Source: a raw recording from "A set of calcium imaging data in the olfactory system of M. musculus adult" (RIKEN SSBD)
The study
In vivo two-photon GCaMP imaging of the mouse olfactory system (sensory neuron cell bodies, their axon terminals in glomeruli, and mitral/tufted cells), comparing activity during nasal airflow and during odors at several dilutions.

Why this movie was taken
It is one of many recordings, a blank (no odor, inferred from the file name) in a concentration series that includes acetophenone and guaiacol. The mouse is living and tracheotomized; artificial sniffing is inferred at one cycle per 0.6 s. GCaMP3 reports calcium in mitral/tufted cells (dendrites in glomeruli, inferred). Both panels show the same 477 x 24 µm strip, 0.66 µm per pixel. Top: gray fluorescence, fixed contrast, lightly smoothed. Bottom: dF/F against the mean of 48-53 s, 4 µm blur: black no change, red +30%, yellow +80%, white +150% or more, blue -25%, cyan -50%. There are 211 frames, 0.104 s apart, each the mean of 3 scans, covering 48.0-69.9 s of a 73 s recording. Stimulus and breathing times are not recorded; odor onset in the odor trials is inferred at about 55 s. There is no motion or bleaching correction, and detector offset is not subtracted.

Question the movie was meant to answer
With sniffing airflow but no odor, does mitral/tufted cell calcium signal change over time, and if so when and where along the strip?

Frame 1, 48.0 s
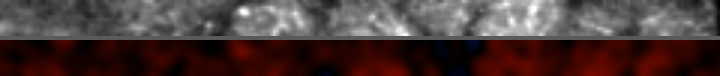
The strip crosses the glomerular layer of the olfactory bulb, where axons of sensory neurons sharing one odorant receptor converge on the apical dendrite tufts of mitral and tufted cells. GCaMP3 in those tufts probably accounts for the rounded, brighter profiles about 50 µm across, the size of small glomeruli or of sections through larger ones. The darker gaps between them are likely periglomerular cell bodies, which lack the sensor, or vessels.

Sensory axons release glutamate onto the tufts. Depolarization and spikes then admit calcium, while periglomerular and granule cells inhibit and time the output. In other work, airflow alone drives many sensory neurons, which respond to mechanical force as well as odor, so mitral/tufted activity can lock to the sniff cycle. This blank asks how much calcium signal airflow produces without odor, and whether it drifts.

At present the tufts sit slightly above their own 48-53 s average, weakly and across most of the strip, with small dips near one dark gap. No glomerulus stands out, so this looks like shared resting or sniff-driven activity rather than an odor-like pattern. The small excess could reflect a sniff phase, slow decline or bleaching over the baseline, or tissue movement; one frame cannot separate these.

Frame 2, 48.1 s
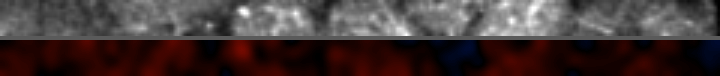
The mitral/tufted tufts stay near rest, and the weak excess over their own average shrinks within 0.1 s. The decline is clearest in the glomeruli at one end of the strip, which go from roughly 8% above average to 2-3%, with a patch at about zero or just below. The dip beside the dark gap deepens a little, while one bright profile's edge stays mildly raised.

A falling sniff phase could lower calcium in many glomeruli together, as sensory input wanes and pumps and buffers clear calcium. GCaMP3 dims slowly, with a half-time near 0.46 s in cell-free tests at 20 °C [PMC4630588] and probably less at body temperature. A step of about 5% does not need complete calcium clearance, because the average itself may contain ongoing sniff-driven calcium, so decay remains possible. The strip stays in register sideways to within about 0.2 µm, which argues against sliding of the tissue; a small depth change or noise could still contribute. Slow bleaching cannot explain a step this quick. One interval cannot show a sniff rhythm; a repeat near 0.6 s would support it.

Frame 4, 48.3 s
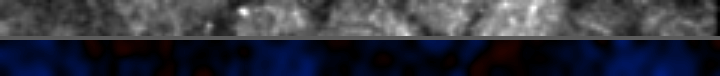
Most mitral/tufted tufts slip from slightly above their own average to slightly below it within about 0.2 s, and no glomerulus activates. The fall is patchy at first, then nearly strip-wide. It is deepest, about 5% below average, in the dimmer glomeruli toward both ends and in the rounded glomerulus next to a dark gap, while part of the brightest glomerulus stays weakly raised.

Because glomeruli with different receptors fall together, a shared cause is likelier than an odor-specific one. Ebbing airflow drive to sensory axons could let calcium drop across many tufts. Falling below average need not mean inhibition, since the average itself may include sniff-driven calcium.

The fall is quick for GCaMP3 but shallow, so it could be partial decay from a sniff-driven level. The tissue does not slide measurably, and the brightest glomerulus holds steady while its neighbours dim, so sideways movement is a poor explanation; a slight depth change remains possible. A rebound within the next few tenths of a second, repeating every 0.6 s, would support a link to the sniff cycle.

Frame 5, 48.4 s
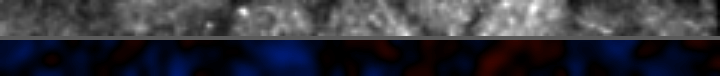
The mitral/tufted tufts stop falling together and begin to differ, still within weak fluctuations around rest. Tufts in the brightest glomerulus and its neighbours in the middle of the strip return to, or slightly above, their average. The rounded glomerulus next to the dark gap instead dips further on one side, and the dimmer glomeruli toward both ends recover only in patches.

A new sniff-driven volley could explain the rise, since GCaMP3 brightens faster than it dims, and glomeruli can differ in airflow sensitivity or sniff phase. A shared drive arriving with different delays would therefore fit. The patches, however, are often smaller than a glomerulus. Sister mitral/tufted cells share input and are electrically coupled there, so real activity would probably spread more evenly through each tuft, and the finest patches are probably noise. The strip stays in register sideways, so tissue movement is a weaker explanation unless it is in depth. This partial rebound does not yet show a sniff rhythm.

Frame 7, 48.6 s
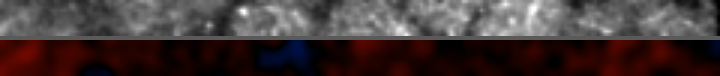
The mitral/tufted tufts rise together to slightly above their own average, so the excess seen at 48.0 s returns after about 0.6 s, one inferred sniff cycle. Most glomeruli cross their average within 0.1 s, then the dimmer ones near both ends, which had dipped most, climb further, to about 5-9%. The patchy rebound at 48.4 s therefore looks like the start of a shared rise.

A fresh airflow volley probably explains this: sensory axons release glutamate onto many tufts at once, and calcium entry brightens GCaMP3 within 100-200 ms. The rise stays small, and no glomerulus stands out as it would with a strong odor response.

The rounded glomerulus by the dark gap only regains its average, and one side dips again, so it takes little part in this cycle; noise or local inhibition could explain the dip. One return is not a rhythm, and airflow-locked movement in depth could mimic it.

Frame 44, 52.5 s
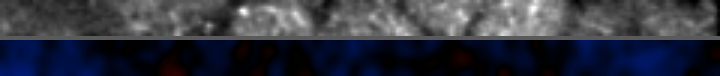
The tufts now pulse with the sniff cycle, and the rounded glomerulus beside the dark gap has passed through a bout of stronger pulses. The end glomeruli rise and fall by about 5% roughly every 0.6 s throughout, several cycles in a row, so sniff airflow is the likely pacemaker.

The rounded glomerulus first pulsed around a lowered level, dipping to about 9% below average and barely reaching it at its best. From 50.4 s its pulses abruptly reached 11-14% above average in four successive cycles, near 50.4, 51.0, 51.6 and 52.2 s, before it fell back to average by 52.5 s. Each rise filled the profile and stopped at its borders while neighbouring tufts changed little and the strip stayed in register, so calcium entry in tufts sharing one input is likelier than movement.

The pulses stay on the sniff beat while their size and level change, which suggests that something slower sets the gain of this glomerulus. Waning periglomerular inhibition, stronger axon release or an extra depolarization of its mitral and tufted cells could do so. Because this bout lies inside the 48-53 s reference, it also raises the glomerulus's own average and makes its quieter cycles look lower. Other glomeruli show no comparable change and no clear drift.

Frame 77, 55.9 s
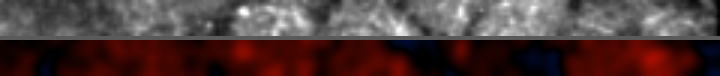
Airflow still paces the tufts, but individual glomeruli now change strength from one sniff to the next. After its strong bout the rounded glomerulus misses a beat at 52.8 s and sinks to 12% below average at 53.1 s, then resumes smaller pulses. The two dimmer glomeruli at the far end from it grow instead: their peaks rise unevenly from about 5% to 9-10% at 53.3-53.9 s, 15% at 54.6 s and 21% at 55.7 s. Growing axon release, falling inhibition or a change in nasal air could cause this.

Within the last cycle the far-end pair rises first. The rounded glomerulus, its neighbour and the opposite end peak about 0.1 s later, at 55.8 s, and most are fading by 55.9 s. The large glomerulus across the dark gap is the exception and is still rising, to about 8%. Different delays of sensory drive could produce this staggered, glomerulus-bounded order; tissue movement fits it poorly.

Odor responses in other trials of this series start at about 54.5-55.5 s, so a flow change or odor residue at blank delivery could have boosted the last pulse. The growth began earlier and needs another cause.

A spot about 10 µm across, near a dark gap, brightens abruptly at 55.2 s, stays about 20% up through the 55.5 s trough, and fades after 55.6 s. It may be an external tufted cell body or a thick dendrite with prolonged calcium entry that is not reset by the sniff.

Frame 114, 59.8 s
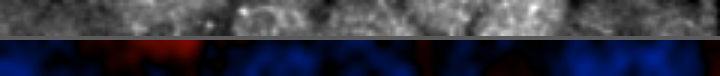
Two glomerular groups now move apart in level while still pulsing with each sniff. The large glomerulus across the dark gap from the rounded one rises at 55.9 s and stays up: it peaks at 6-10% in each cycle and never returns to its average, and the elevation is strongest along one side of the profile. The far-end pair does the reverse. After one last pulse of about 6% at 56.3 s, each peak is lower than the one before, until even its best moment, near 59.3 s, is about 3% below average and its troughs reach about 9% below.

Sustained glutamate release onto one set of tufts, with inhibition of another, would give this pattern. In both acetophenone trials viewed from this strip, the same large glomerulus is strongly excited and the same pair suppressed through the odor period, whereas guaiacol excites both. A trace of acetophenone left in the delivery line is therefore a good candidate, although a flow change at the valve could act on the same cells. Inhibition of the pair probably comes through periglomerular or other local interneurons; reduced sensory drive would look similar.

The rounded glomerulus keeps pulsing by about 6-12% in each cycle, with its latest peak near 59.4 s. The tissue does not slide, and neighbouring glomeruli change in opposite directions, so movement or bleaching cannot easily explain the divergence; a small depth change may exaggerate the one-sided patch.

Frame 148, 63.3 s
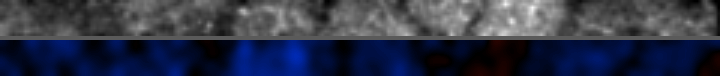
The divided state of the bulb ends here, with the suppressed glomeruli released almost at once. Until 61.5 s the far-end pair is held down: it still pulses at the sniff period, but its peaks stay 4-5% below average and its troughs reach 12% below. Between 61.4 and 61.7 s it jumps to about 14% above average, the largest pulse of this interval there, and then settles to ordinary pulses of about 5-6%, as at 62.9 s. The large glomerulus across the dark gap keeps its elevation until about 62 s and is back to average by 62.7 s.

Loss of inhibition, with sensory drive still arriving each sniff, fits the pair's abrupt return, and the overshoot may be rebound excitability. The held-down state lasted about 5-6 s. In acetophenone trials from the same strip the pair's suppression also ends abruptly, at about 61.0 s, and its pulses return. This match supports an odor residue or flow change during blank delivery, although the valve time is unrecorded.

The rounded glomerulus pulses by about 8-14% up to 61.7 s, then weakens: it peaks about 2% below average near 63.0 s and is 11% below at 63.3 s. Weaker input or periglomerular inhibition could explain this; the glomerulus stays in register and neighbours do not sink as far. The pair's peak at 62.9 s precedes the opposite end's by no more than one sample, consistent with a small, regular delay.

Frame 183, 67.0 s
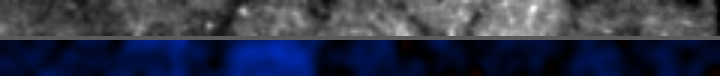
Airflow probably still delivers a volley each sniff, and the tissue's state is much as it was near 63 s. Tufts at both ends pulse to only about 2-6% above average in each cycle. In the latest one they rise from a trough at 66.4 s, peak within the same sample or two at 66.5-66.6 s, and are below average again by 66.9 s. The middle glomeruli respond unevenly: one reaches about 7% at 66.0 s, then barely rises in the next cycle, so sniff-coupled drive remains strongly glomerulus-specific.

The rounded glomerulus shows two processes at once. Its tufts pulse with the sniff but around a lowered level. They exceed average only slightly, near 64.1 and 64.8 s, reach 2-3% below it at 66.5 s, and sink to 13% below, the deepest level on the strip, at 66.9-67.0 s. Sensory input therefore probably still reaches them, under sustained periglomerular inhibition or reduced tonic release. Its average includes the strong bout of 50.4-52.2 s, which makes part of this lowering relative. Stable registration and steadier neighbours argue against movement.

The two ends peak too close together in this last cycle to rank. A delay shorter than the 0.1 s sampling interval could hide in a single cycle, so this near tie does not rule out the pair's usual lead.

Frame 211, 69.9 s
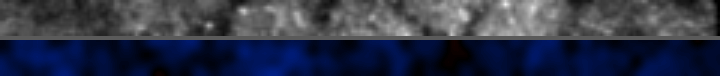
Airflow probably still delivers a volley each sniff, and the rounded glomerulus comes out of its low state. It is still about 11% below average at 67.6 s, then its next pulses reach about 8% above at 67.9 and 68.4 s, when the pair manages only 2-4%. Later peaks, at 69.0 and 69.5 s, are smaller, about 3%, and all glomeruli fall together into the trough at 69.9 s. Recovery within one cycle, while neighbours change little, fits lifted inhibition or renewed release better than reversal of bleaching or a shift of the whole tissue.

The far-end pair begins rising at 69.4 s and peaks at about 8% at 69.5 s. The opposite end and rounded glomerulus peak in the same sample, but fits to these cycles place the pair about 0.04 s ahead of the opposite end and 0.08 s ahead of the rounded glomerulus. Slightly earlier sensory drive could produce such an order.

The middle glomeruli are not silent: the brightest pulses to about 5% at 67.8 s, then stays below average to the end. Weak bleaching or lower tonic drive may contribute a few percent there. In this interval activity comes as brief, glomerulus-specific pulses whose strength varies between cycles, with no strip-wide rise.

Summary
In each glomerulus, sensory axons sharing a receptor excite mitral/tufted cell tufts with glutamate, calcium entry brightens GCaMP3, and periglomerular and granule cells inhibit and time the output. Here tufts across most of the strip pulsed every 0.60 s throughout, by about 5% either way at both ends and in the rounded glomerulus and by 1-3% in the middle. Each glomerulus pulsed largely as a unit and the strip did not slide measurably, so sniff-driven calcium is the likeliest source.

Slower changes rode on this rhythm. The rounded glomerulus gave four strong pulses (11-14%) from 50.4 to 52.2 s, dipped at 53.1 s, pulsed strongly again from 55.8 to 61.7 s, ran low from about 62 to 67.6 s, and recovered at 67.9 s. The far-end pair's pulses grew from 53.3 s to 21% at 55.7 s. Its level then fell, with peaks below average from about 58.2 to 61.1 s, before a jump to 14% at 61.7 s. Over nearly the same period, 55.9 to about 62 s, the large glomerulus between the rounded one and the opposite end stayed above its average.

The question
Largely answered: mitral/tufted signal changes without odor on two time scales. Sniff-period pulses occur through the whole record, mostly below 10% and at most about 21% as whole-glomerulus means. Level changes lasting seconds are glomerulus-specific, with no lasting strip-wide rise and only a few percent of possible bleaching. Sniff-paced activity without odor fits other work, where calcium in 67.5% of tufted but 17.8% of mitral cells locked to the sniff in anesthetized mice [PMC7378796], so tufted dendrites may contribute most here. Airflow as the cause is unproven because breathing and valve times are missing; movement in depth cannot be excluded.

This trial may not be a clean blank. From about 56 to 61.5 s its pattern partly resembles a weak acetophenone response: in acetophenone trials from this strip the large glomerulus is excited and the pair suppressed from about 55.0 to 61.0 s. Guaiacol excites both. The best estimate of airflow-only activity is therefore the time before about 55 s.

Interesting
1. The large glomerulus rose and the pair sank for about 6 s, the length of the odor period, and the pair then returned abruptly. Residual acetophenone is the leading guess; a flow change at the valve is the main rival. The opposed changes are certain and their timing matches well, but the wider match is partial, since the other acetophenone-sensitive glomeruli hardly changed in level. In awake mice, suppression of some glomeruli grows with excitation of others [PMC11908152], so lateral inhibition is plausible. Test with clean tubing, no-valve trials and recorded flow, then block GABA receptors.

2. The rounded glomerulus changed its gain between sniffs, including a four-pulse bout before any likely delivery, and the pair's growth also began before 55 s. Spontaneous shifts in inhibition, axon release or nasal air could cause this. Confidence in the changes is high, in their cause low. Image sensory axon terminals in the same glomeruli to separate input from local control.

3. The pair usually led the opposite end by about 0.04 s and the rounded glomerulus by about 0.05 s, in roughly 80% of 36 cycles, through all the changes in strength. Airflow sensitivity or receptor location in the nose could set this. The order is moderately certain although each delay is shorter than one sample; scan timing along the strip alone fits poorly, because the rounded glomerulus is nearer the pair yet later. Test with faster scanning, varied flow and a calcium-insensitive reference fluorophore.

